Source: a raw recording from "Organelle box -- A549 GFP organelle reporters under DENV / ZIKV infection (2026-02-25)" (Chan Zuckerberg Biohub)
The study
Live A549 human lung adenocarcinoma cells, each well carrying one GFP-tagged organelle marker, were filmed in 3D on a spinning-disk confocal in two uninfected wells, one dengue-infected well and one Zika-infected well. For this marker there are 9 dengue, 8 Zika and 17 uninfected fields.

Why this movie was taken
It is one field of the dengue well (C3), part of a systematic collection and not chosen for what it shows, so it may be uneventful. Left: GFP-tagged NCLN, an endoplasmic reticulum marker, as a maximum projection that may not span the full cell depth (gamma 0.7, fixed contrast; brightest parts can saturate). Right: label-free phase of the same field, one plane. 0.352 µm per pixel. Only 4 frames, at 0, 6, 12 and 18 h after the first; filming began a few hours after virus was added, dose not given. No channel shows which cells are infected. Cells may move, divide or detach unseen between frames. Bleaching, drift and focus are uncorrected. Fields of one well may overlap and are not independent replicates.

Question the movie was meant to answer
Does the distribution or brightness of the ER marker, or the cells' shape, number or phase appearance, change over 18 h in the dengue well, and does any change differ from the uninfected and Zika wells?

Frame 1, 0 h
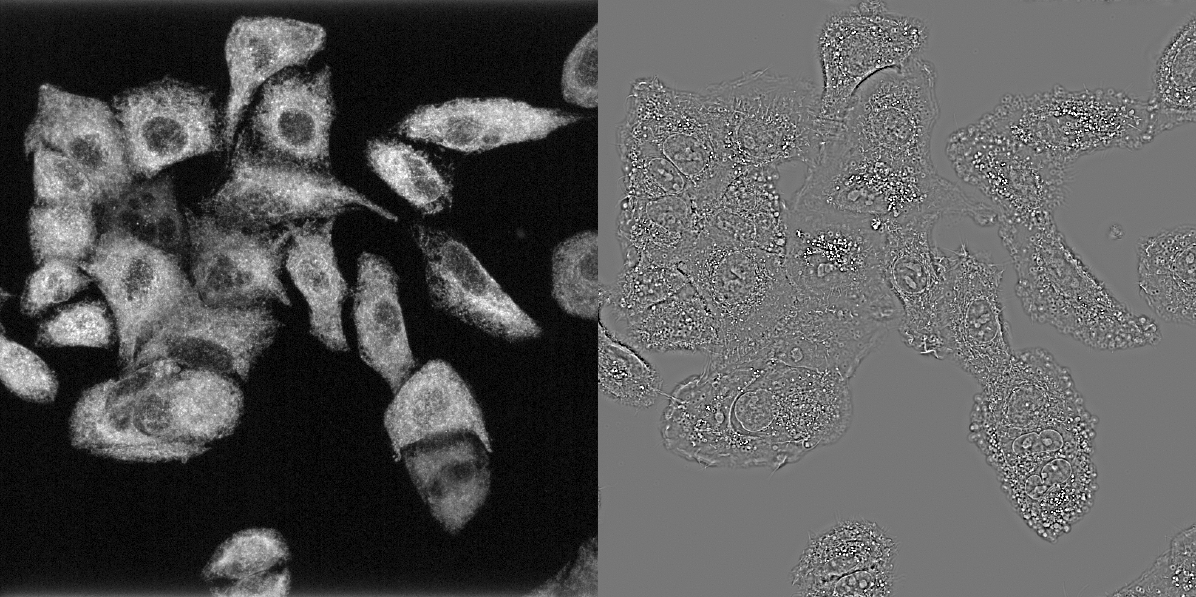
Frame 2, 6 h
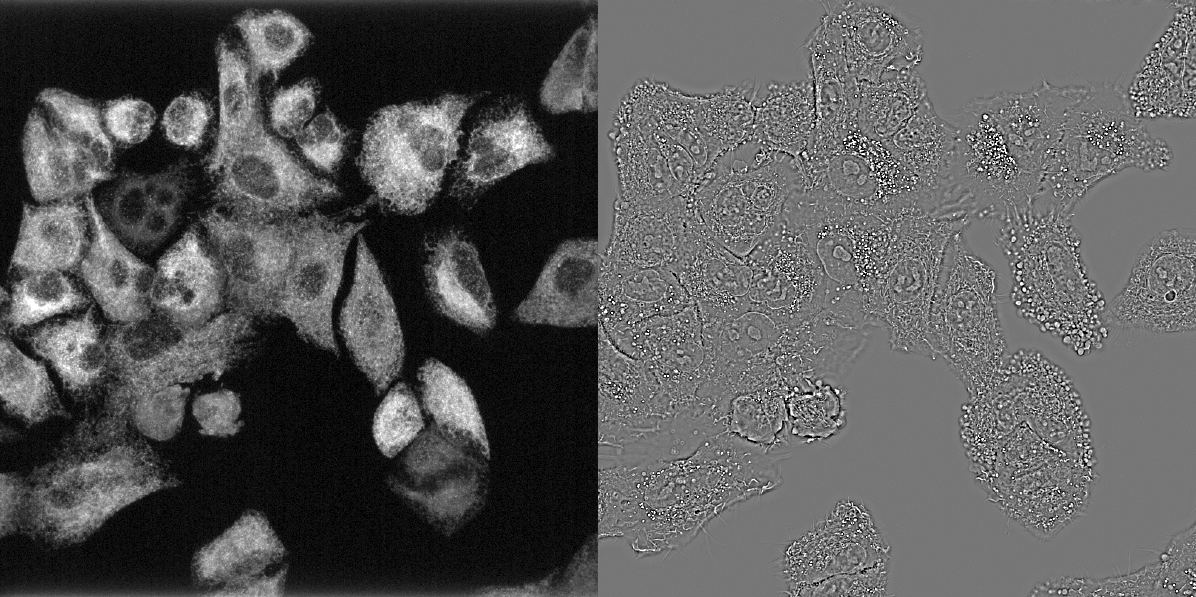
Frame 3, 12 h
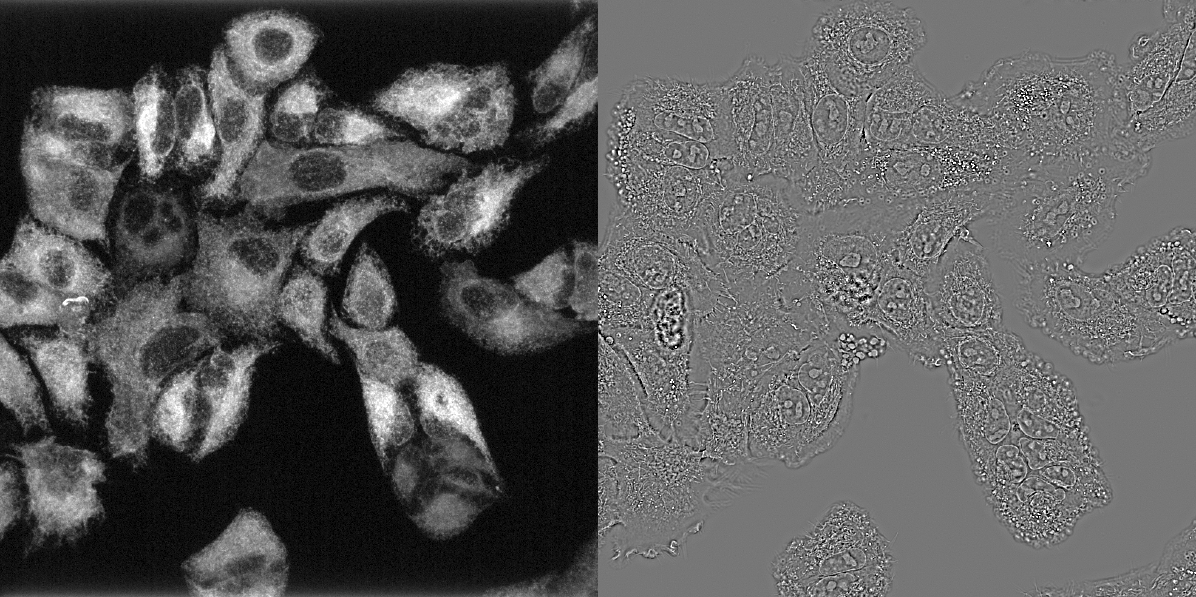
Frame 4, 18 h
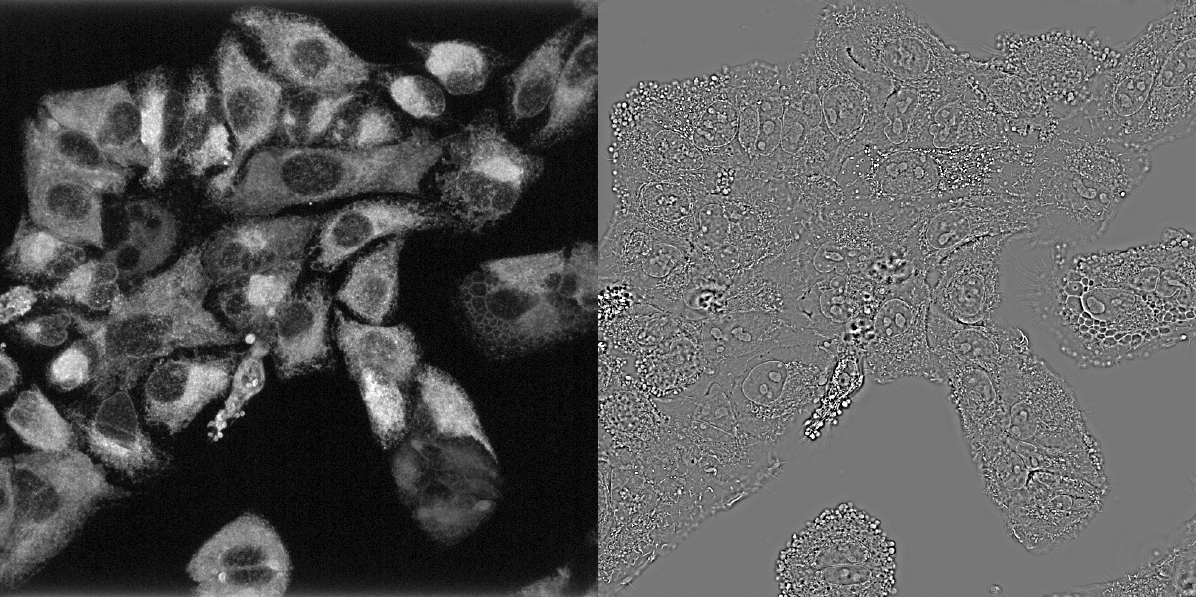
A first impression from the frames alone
A honeycomb of vacuoles with NCLN-containing walls appears within one 6 h interval. Frames: at 18 h the cell is packed with phase-clear, closely apposed vacuoles around the nucleus and out to its periphery. Thin walls containing NCLN separate them, and the cell is still spread and attached. At 12 h the likely same cell has no large vacuoles. Established knowledge: flaviviruses, best described for Zika, can cause ER-derived vacuolation and paraptosis-like death. Inference: this may be ER lumen swelling, perhaps from blocked protein export or proteostatic stress. Endolysosomal vacuoles or macropinosomes squeezing normal ER into the gaps would look much the same. The notes found no similar honeycomb in the five other fields viewed.

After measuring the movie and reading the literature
Two dengue-well cells fill with ER-walled foam
Two lung cells, in two of the three dengue-well fields examined, were partly filled at 18 h with a foam of watery bubbles about 2-3 micrometres wide, with a protein of the endoplasmic reticulum in the walls between them; what the bubbles are and whether the virus caused them is untested.

Two tests this finding needs could not be run. No lumen, lysosome or uptake marker shows what the vacuoles are, and no viral marker shows whether the cells were infected. What follows is morphology from 2 cells.

In the main field a cell by the right margin changes between 12 and 18 h. At 12 h it is spread, with granular cytoplasm and continuous ER. At 18 h its left rim and lower band are a foam of closely packed phase-dark compartments with a fine NCLN-GFP mesh between them. The cell is still attached and keeps a patch of dense ER beside the nucleus. Lumens are about 2-3 µm wide, and their phase walls exceed granule rims in controls (140-144 against 123-127).

Could processing have made it? The phase image is one plane, so projection cannot have created the vacuoles. Projection does limit the GFP: it adds haze to lumens and cannot tell closed shells from ER lying between vacuoles. Four frames also hide how fast and by what steps the foam formed.

The first reader's notes found no second case; there is one. DENV_2, same well, has a honeycomb cell at 18 h, very probably a different cell. That makes 2 of 3 dengue, 0 of 1 Zika and 0 of 2 uninfected fields, scored by eye and not blind. Only 6 of 34 fields were opened.

Measurements against: in the main cell the averaged GFP profile around phase minima does not differ from the same cell at 12 h or from uninfected cytoplasm. Regional GFP/phase correlations are near zero, and DENV_2's first ring test fell inside its null. Four automated searches missed the visible honeycombs. A later alignment test supports GFP walls in both cells, but used few vacuoles and the best of many shifts.

Swollen ER (about 45%) and endolysosomal vacuoles squeezing the ER (about 43%) are nearly even, because NCLN would line the walls either way. Viral cause is about 55%: the dengue-only pattern is suggestive, but the third dengue field and the Zika field gave no clear example.

The nearest opened account is a review describing ER-derived vacuolation in Zika infection; for dengue it is vacuolated blood phagocytes. The original Zika study could not be opened. What remains new is narrow: a live view of two such A549 cells in a dengue well. It is a real, rare event of a known kind, with mechanism and cause open.

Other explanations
(1) Endolysosomal vacuoles or macropinosomes with normal ER in the gaps, about 43%. For: predicts the same mesh. Against: nothing decisive; small, uniform foam is only weak evidence.

(2) Swollen mitochondria or a mixture, about 10%. For: described in paraptosis. Against: untested here.

(3) Lipid droplets, about 2%. Against: lumens phase-dark beside bright dense bodies.

(4) Display, focus or projection artefact creating the vacuoles, under 1%. Against: they are in the single-plane phase image, which is not projected, as well as in GFP, in two fields.

(5) Cause other than virus (spontaneous stress, light, dying cell), about 45%. For: 2 events, 1 well, no replicate dengue well, no clear case in the Zika field. Against: 0 of 2 uninfected fields, too few to exclude it.

(6) One cell counted twice in overlapping fields, unlikely. Nuclei, foam layout and neighbours differ; edge strips at 18 h match only to r=0.38 (left-right neighbours only).

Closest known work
Nearest opened: PMC6971992 (review, passages), which summarises ER-derived vacuoles and paraptosis-like death in Zika-infected cells by time-lapse and electron microscopy. Same: flavivirus, vacuoles, ER. Differs: Zika, origin established there; no dengue honeycomb in the passages read.

PMC8121593 (passages opened): nearest for dengue; vacuolated monocytic phagocytes, attributed to TNF-alpha. Differs: blood cells, ER origin not shown.

PMC7508361 (passages opened): vacuolated Zika-infected myoblasts by electron microscopy. Differs: virus, cell, method.

PMC9555206 (passages opened): 88% of Zika-positive neural progenitors vacuolated. Differs: virus, cell, and far commoner than here.

PMC9640912 (passages opened): live ER reporter in dengue-infected U2OS cells; rising ER signal; the searched terms returned no vacuole passage.

PMC5470047 (Monel 2017, original Zika study): could not be opened; known from citing papers only.

PMC2045667 (abstract only): unfolded protein response to dengue in A549.

Left as new: only the live sight of two A549 cells in a dengue well with foam and NCLN in its walls. Not found in a limited search.

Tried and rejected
Three automated honeycomb detectors and a phase/GFP texture correlation failed to pick out the two visible honeycombs and fired on granules, mitotic or blebbing cells and edges. Their outputs, including "0 vacuoles at 12 h", are not evidence of absence. The watershed count of 100 included many granules and is discarded. Large dark perinuclear lobes in ZIKV_3 mostly coincide with nuclei in phase. A phase-dark patch cut by the left edge of ZIKV_3 at 18 h stays unclassified. Small dark dots in uninfected flat cells lack touching walls.

